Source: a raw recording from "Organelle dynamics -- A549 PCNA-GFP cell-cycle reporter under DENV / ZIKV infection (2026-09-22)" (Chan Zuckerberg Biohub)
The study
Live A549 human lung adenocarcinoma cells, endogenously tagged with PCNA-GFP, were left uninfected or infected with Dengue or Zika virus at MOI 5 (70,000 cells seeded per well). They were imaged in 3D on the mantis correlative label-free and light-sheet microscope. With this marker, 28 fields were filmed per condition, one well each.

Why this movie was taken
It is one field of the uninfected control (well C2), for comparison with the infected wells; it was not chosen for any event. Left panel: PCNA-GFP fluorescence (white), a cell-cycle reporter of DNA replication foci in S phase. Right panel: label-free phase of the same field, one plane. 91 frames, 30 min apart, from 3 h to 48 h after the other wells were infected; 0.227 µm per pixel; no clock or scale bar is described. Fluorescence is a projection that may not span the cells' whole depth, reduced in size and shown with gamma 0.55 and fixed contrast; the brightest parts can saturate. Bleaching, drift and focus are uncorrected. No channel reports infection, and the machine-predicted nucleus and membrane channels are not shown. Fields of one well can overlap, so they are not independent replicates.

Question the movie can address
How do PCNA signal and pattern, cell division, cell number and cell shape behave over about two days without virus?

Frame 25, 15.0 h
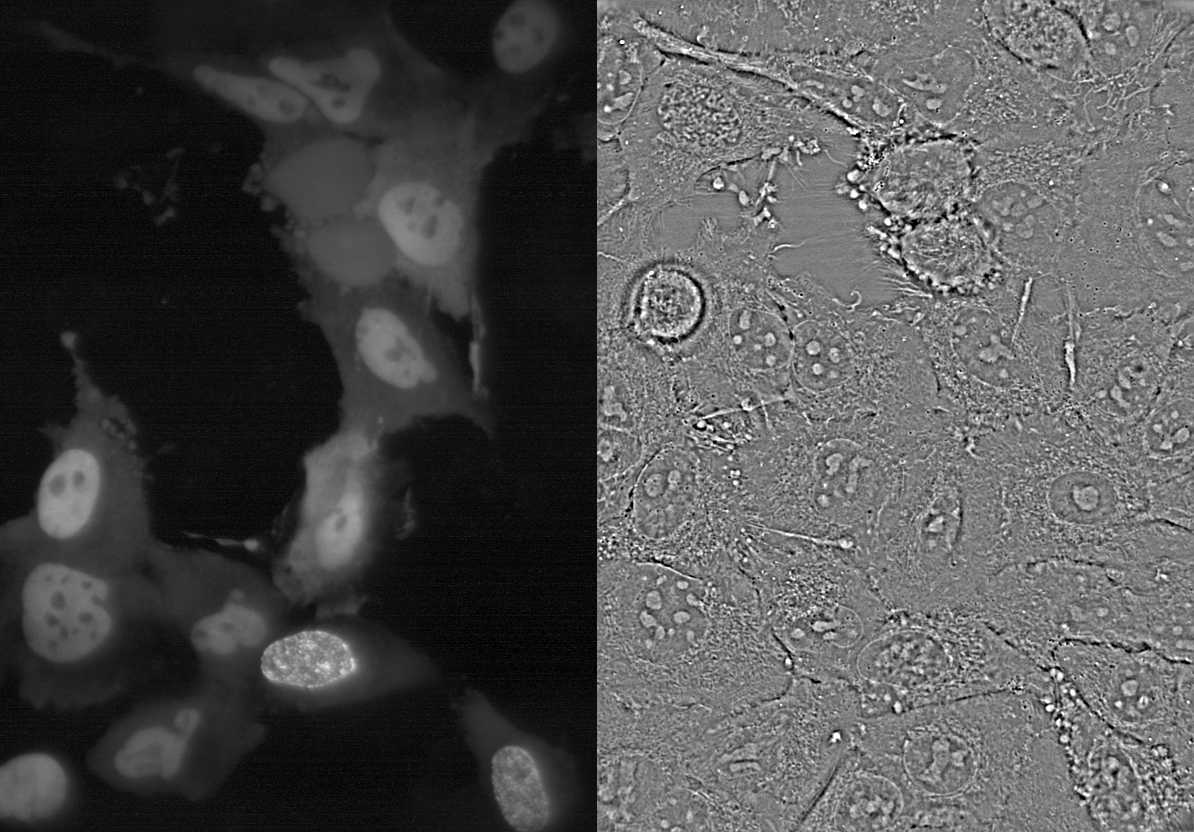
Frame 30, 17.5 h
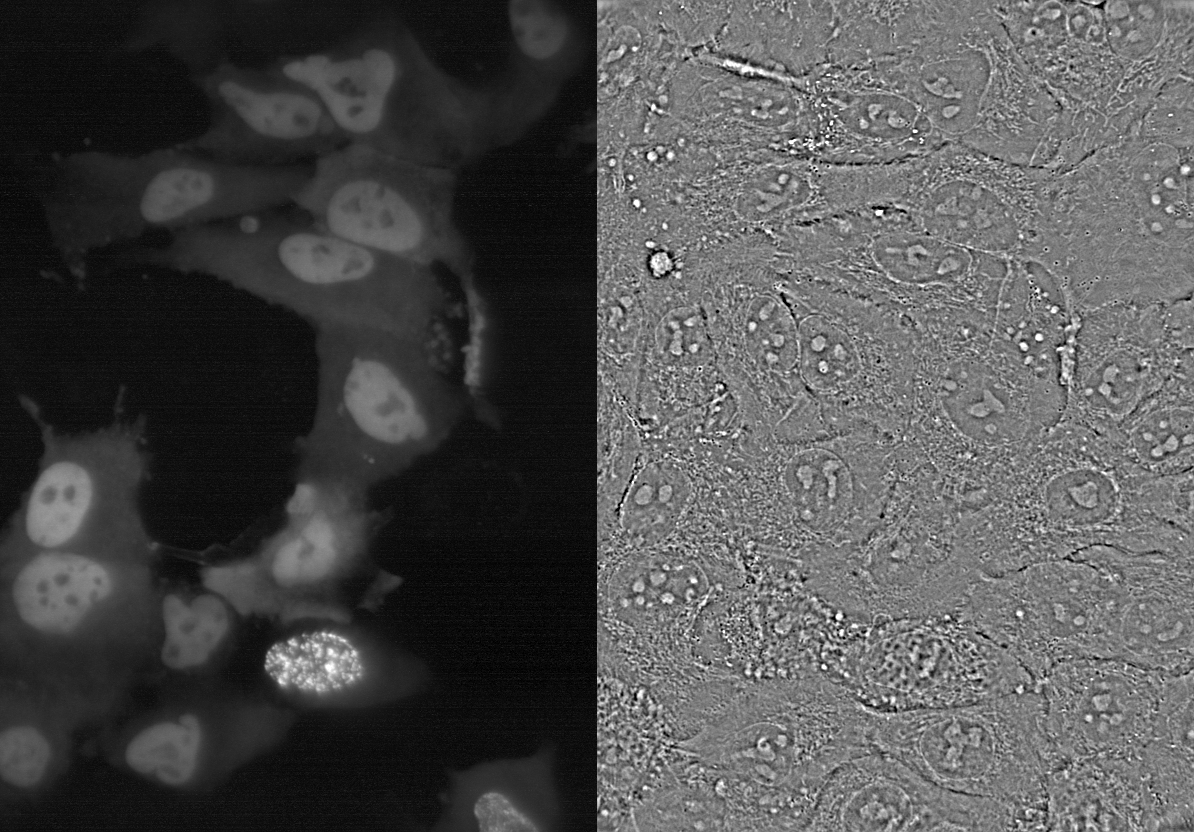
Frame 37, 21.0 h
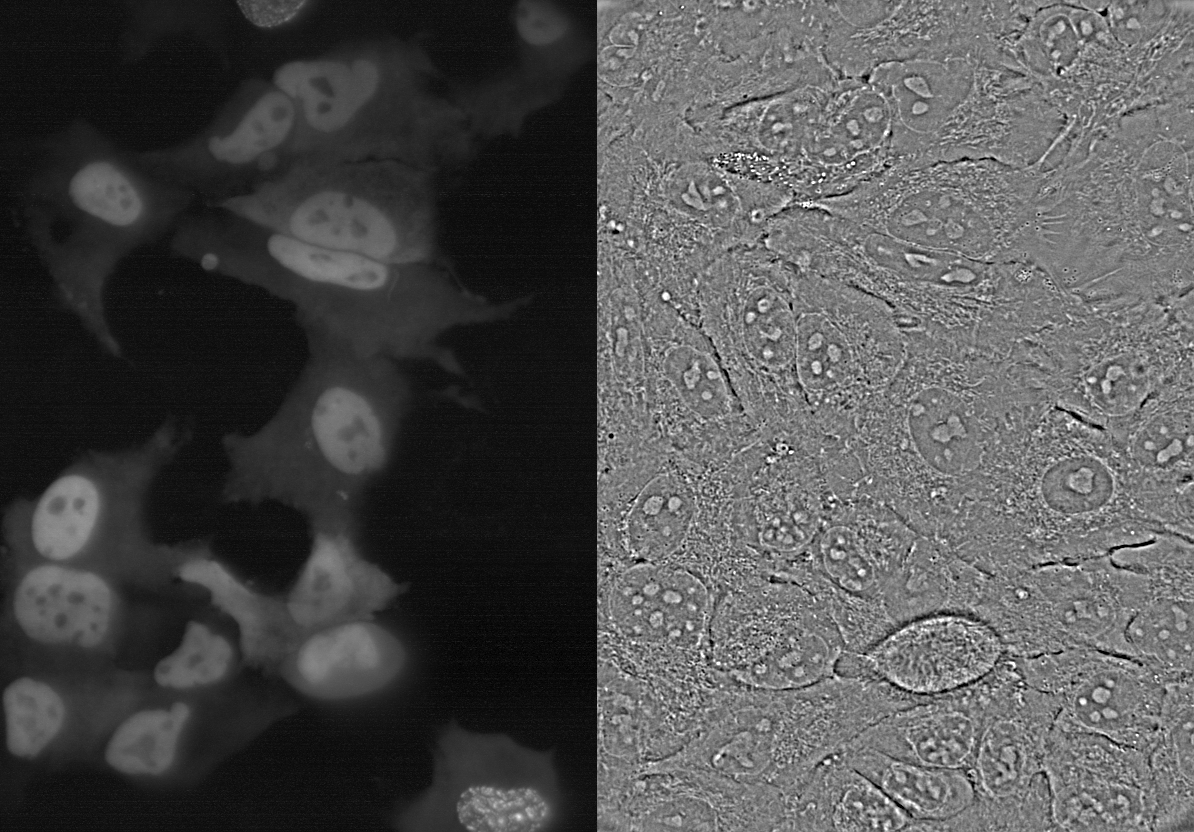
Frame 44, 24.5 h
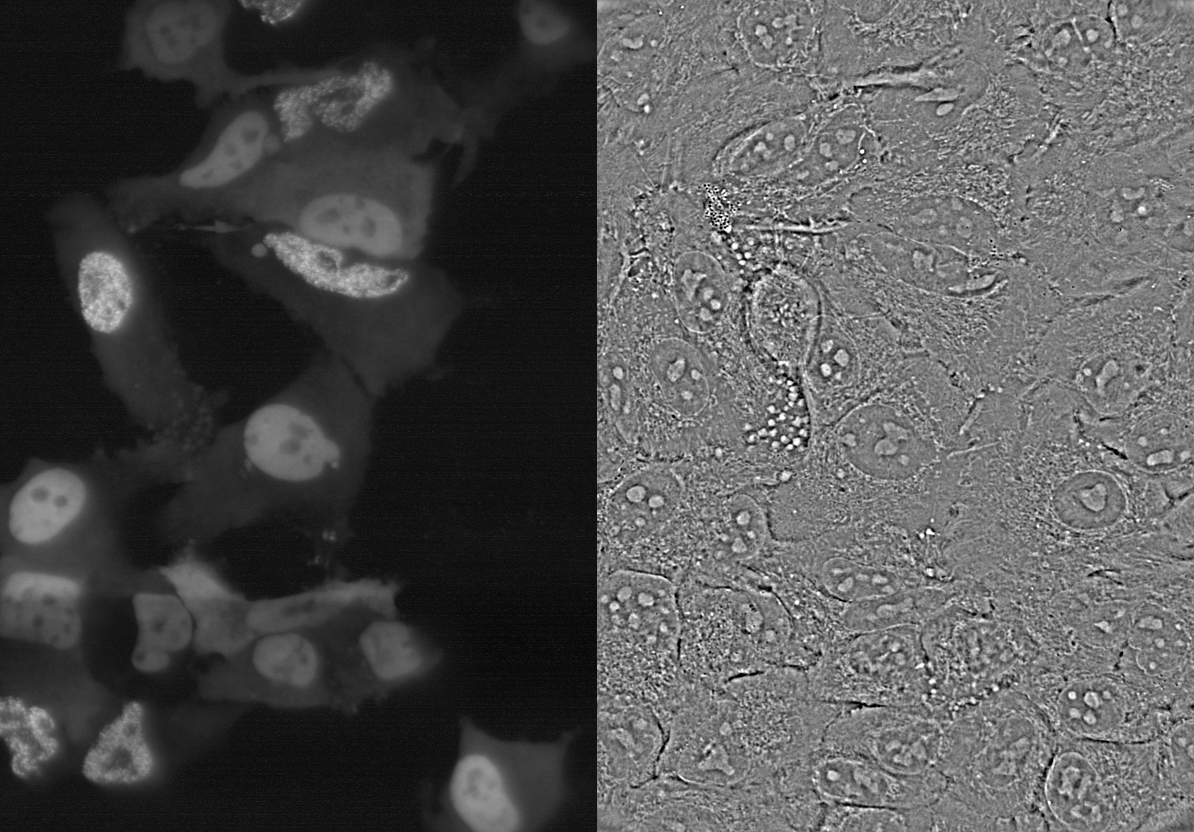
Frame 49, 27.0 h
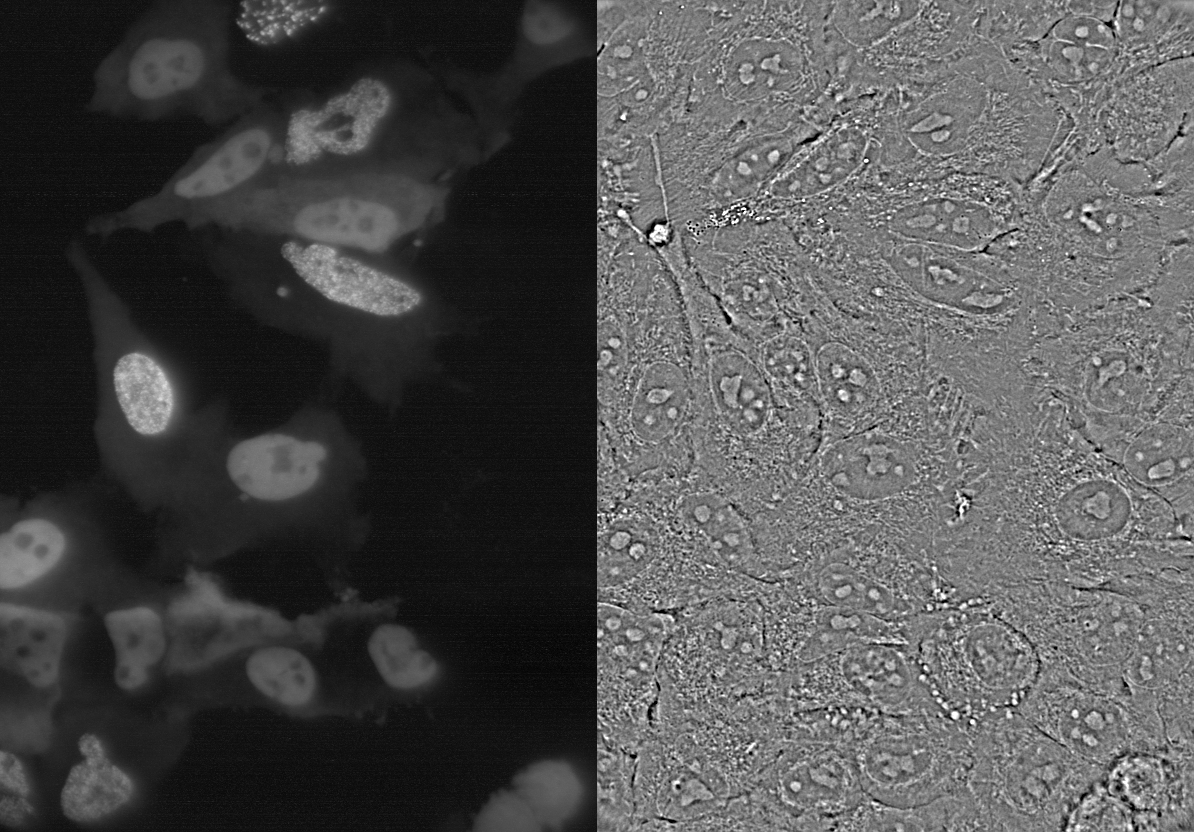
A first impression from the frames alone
Candidate PCNA-positive micronucleus that does not visibly load foci when its main nucleus replicates. Seen: a small smooth round body, brighter than the cytoplasm and about a fifth of the nuclear length, lies midway between the sisters at 17-18 h. It then stays with the narrow-nucleus daughter through about 27 h. When that nucleus fills with foci at 22 h, the body stays smooth and dim, and it is no longer distinct by 28.5-30 h. No similarly refractile phase particle stands out there, unlike the debris seen earlier. Known: lagging chromosomes form micronuclei, which often import and replicate poorly. Inference: the 15 h mitosis left a chromosome or fragment that missed the shared S-phase start. Later rupture, fusion with the nucleus or concealment under it could explain its loss. A midbody remnant or cytoplasmic bleb is the main rival. Earlier notes do not mention it.

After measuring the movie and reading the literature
Small PCNA-bright body after division, nature unproven
In one cell, a small round PCNA-containing body appeared after division, showed no replication spots when the cell's nucleus did, then condensed and faded over about 14 hours; without a DNA label it cannot be told whether it was a stray mini-nucleus or a sealed drop of cytoplasm.

No test of DNA, envelope or depth is possible with this movie, so the nature of the body, and any link to replication, is untested. What is seen is one body in one uninfected cell.

When a PCNA-GFP cell divides, nuclear PCNA spreads through the mitotic cytoplasm and is imported again into each daughter nucleus. One division at about 15 h left something extra: a smooth round body in the cleft between the sisters, separable from 15.5-16 h and then carried by the lower daughter. The first reader saw it correctly. It is 3.7 µm wide and several times brighter than the cytoplasm. At 22-22.5 h, when its nucleus fills with replication foci, texture is high in equal-sized patches of the nucleus and low in the body (2 of 2 clean frames); later absence of foci is by eye.

Its later life was described incompletely. Between 22.5 and 26.5 h its intensity doubles; it then loses signal abruptly at 27 h, shrinks to 1.3 µm and is traceable to 29.5 h in plain view. Concealment beneath the nucleus is not needed.

Two histories remain close. In the first (about 45%), a lagging chromosome formed a micronucleus that missed S-phase entry and later collapsed. Its ratio to the nucleus stayed at 0.47-0.54 over 11 G1 frames while both brightened, with no significant shrinkage, and 0 of 4 other divisions followed for at least 4 h left such a body despite blebbing. Asynchronous micronuclear replication and rupture are well documented.

In the second (about 40%), a cytoplasmic bleb of cytokinesis was sealed off and kept. The starting level, 0.093-0.098, is that of mitotic cytoplasm (0.103) and of neighbouring blebs (0.078-0.102). The body is only half as bright as its nucleus, whereas nuclear fragments in field_C_2_0112 nearly match theirs, and its end resembles digestion; degradation of micronuclei was rarely or never seen in HeLa. In 1 of 5 other movies a particle that came from a cell edge was also PCNA-bright and foci-free beside S-phase nuclei, so this appearance does not diagnose a micronucleus.

The projection cannot invent the body but could set an object above the cell inside its outline, blur small foci or add to the final fading. The host nucleus completes S phase and divides at about 41.5 h. The full sequence appeared in 0 of 5 other movies. The nearest paper opened is PMC6910827; only a live PCNA time course would be new, and only if DNA were shown. The record has no paper. The original 3D stack with a DNA or lamin label in repeat cells would decide.

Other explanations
1. Sealed drop of mitotic cytoplasm (bleb) taken into or lying on the daughter, then concentrated and digested: about 40%. For: emerges among many blebs; starting level matches mitotic cytoplasm and blebs; narrowing with brightening at 26-26.5 h, then fading. Against: level did not stay fixed but rose about 27% in G1 in step with the nucleus, without significant shrinkage, which a sealed drop does not predict; the content proxy (amplitude x radius cubed) was not constant, 19 at 16.5 h, 30-44 at 17-21.5 h, 20-31 at 22-24.5 h, 37-44 at 25-26.5 h; 0 of 4 other divisions left one; less refractile than the blebs. Uptake was not seen.
2. Debris or apoptotic body from another cell, in or above the daughter: about 8%. Precedent in 1 of 5 other movies (field_C_2_0045); appearance in the cleft at division is against it.
3. Midbody remnant: about 3%. A separate refractile particle is the likelier midbody.
4. Pinched-off nuclear bleb: about 3%. Separate from first sight; a smooth bleb on another nucleus at 36.5-38 h shows that such blebs occur.
5. Imaging artefact: about 1%. Some 28 consecutive frames, moving with the cell.
Projection: the raw 3D data are reduced to a projection of unstated type and depth. It cannot create the body, but it can place something above the cell apparently inside it, blur small foci, and contribute to the final fading if the body left the projected depth. Body core did not follow local background frame to frame (slope 0.21 +/- 0.34, n = 17), more like a maximum than a sum, but not decisive. Half-hour sampling misses the moment of segregation.

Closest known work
NEAREST, PMC6910827 (opened passages): transferred micronuclei in HCT116/RPE1 often replicate asynchronously with the primary nucleus (EdU), including primary-positive/micronucleus-negative cells; small ones lack lamin B1 and tend to rupture. Same: a small nucleus silent while the main one replicates. Differs: DNA stained, fixed, induced. Left as new, only if this body is a micronucleus: a live PCNA time course in one untreated cell.
PMC10307639 (opened passages): states that micronuclear DNA is under-replicated through defective import or dilution on rupture.
PMC8605325 (opened passages): about half of induced RPE-1 micronuclei ruptured by 24 h after release, around G1/S.
PMC7502055 (opened passages): live H2B-GFP; most micronuclei persist, 10-20% reincorporate, degradation rarely or never seen; PCNA, unlike H2B, can leave while DNA remains.
PMC6639393 (opened passages): internalised midbodies; some degrade within hours, 57% persist at 16 h; precedent for the uptake rival, with different cargo.
PMC6051344, PMC7994562, PMC5087666, PMC4922577: search openings only.

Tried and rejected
My first draft favoured the bleb on near-constant content and shrinkage during nuclear growth. The added tests went against it: no significant G1 shrinkage, a steady ratio to the nucleus and 0 of 4 comparable divisions leaving such a body, so the two readings are now close and neither is claimed. A 46 h division could be followed only about 2 h and is not counted; a lower-left division at about 10.5 h was not followed closely.
Single-seed tracking lost the body; per-frame seeds with centroid refinement replaced it. Contaminated or mis-centred values at frames 27, 41 and first-pass 42-43 are not used. Nuclear segmentation merged with a neighbour in many frames, so G1 nuclear intensity used hand-placed points.
The small-round-body detector recovered this body (frames 29-52) and ran on all six movies; it gave 7 other tracks, among them dying cells or debris in the Zika movie. Nuclear lobes that load foci in field_C_2_0213 are larger and joined to their nucleus, so there is no size-matched positive control for foci in a true micronucleus. Concealment under the nucleus was rejected: it shrinks in plain view.

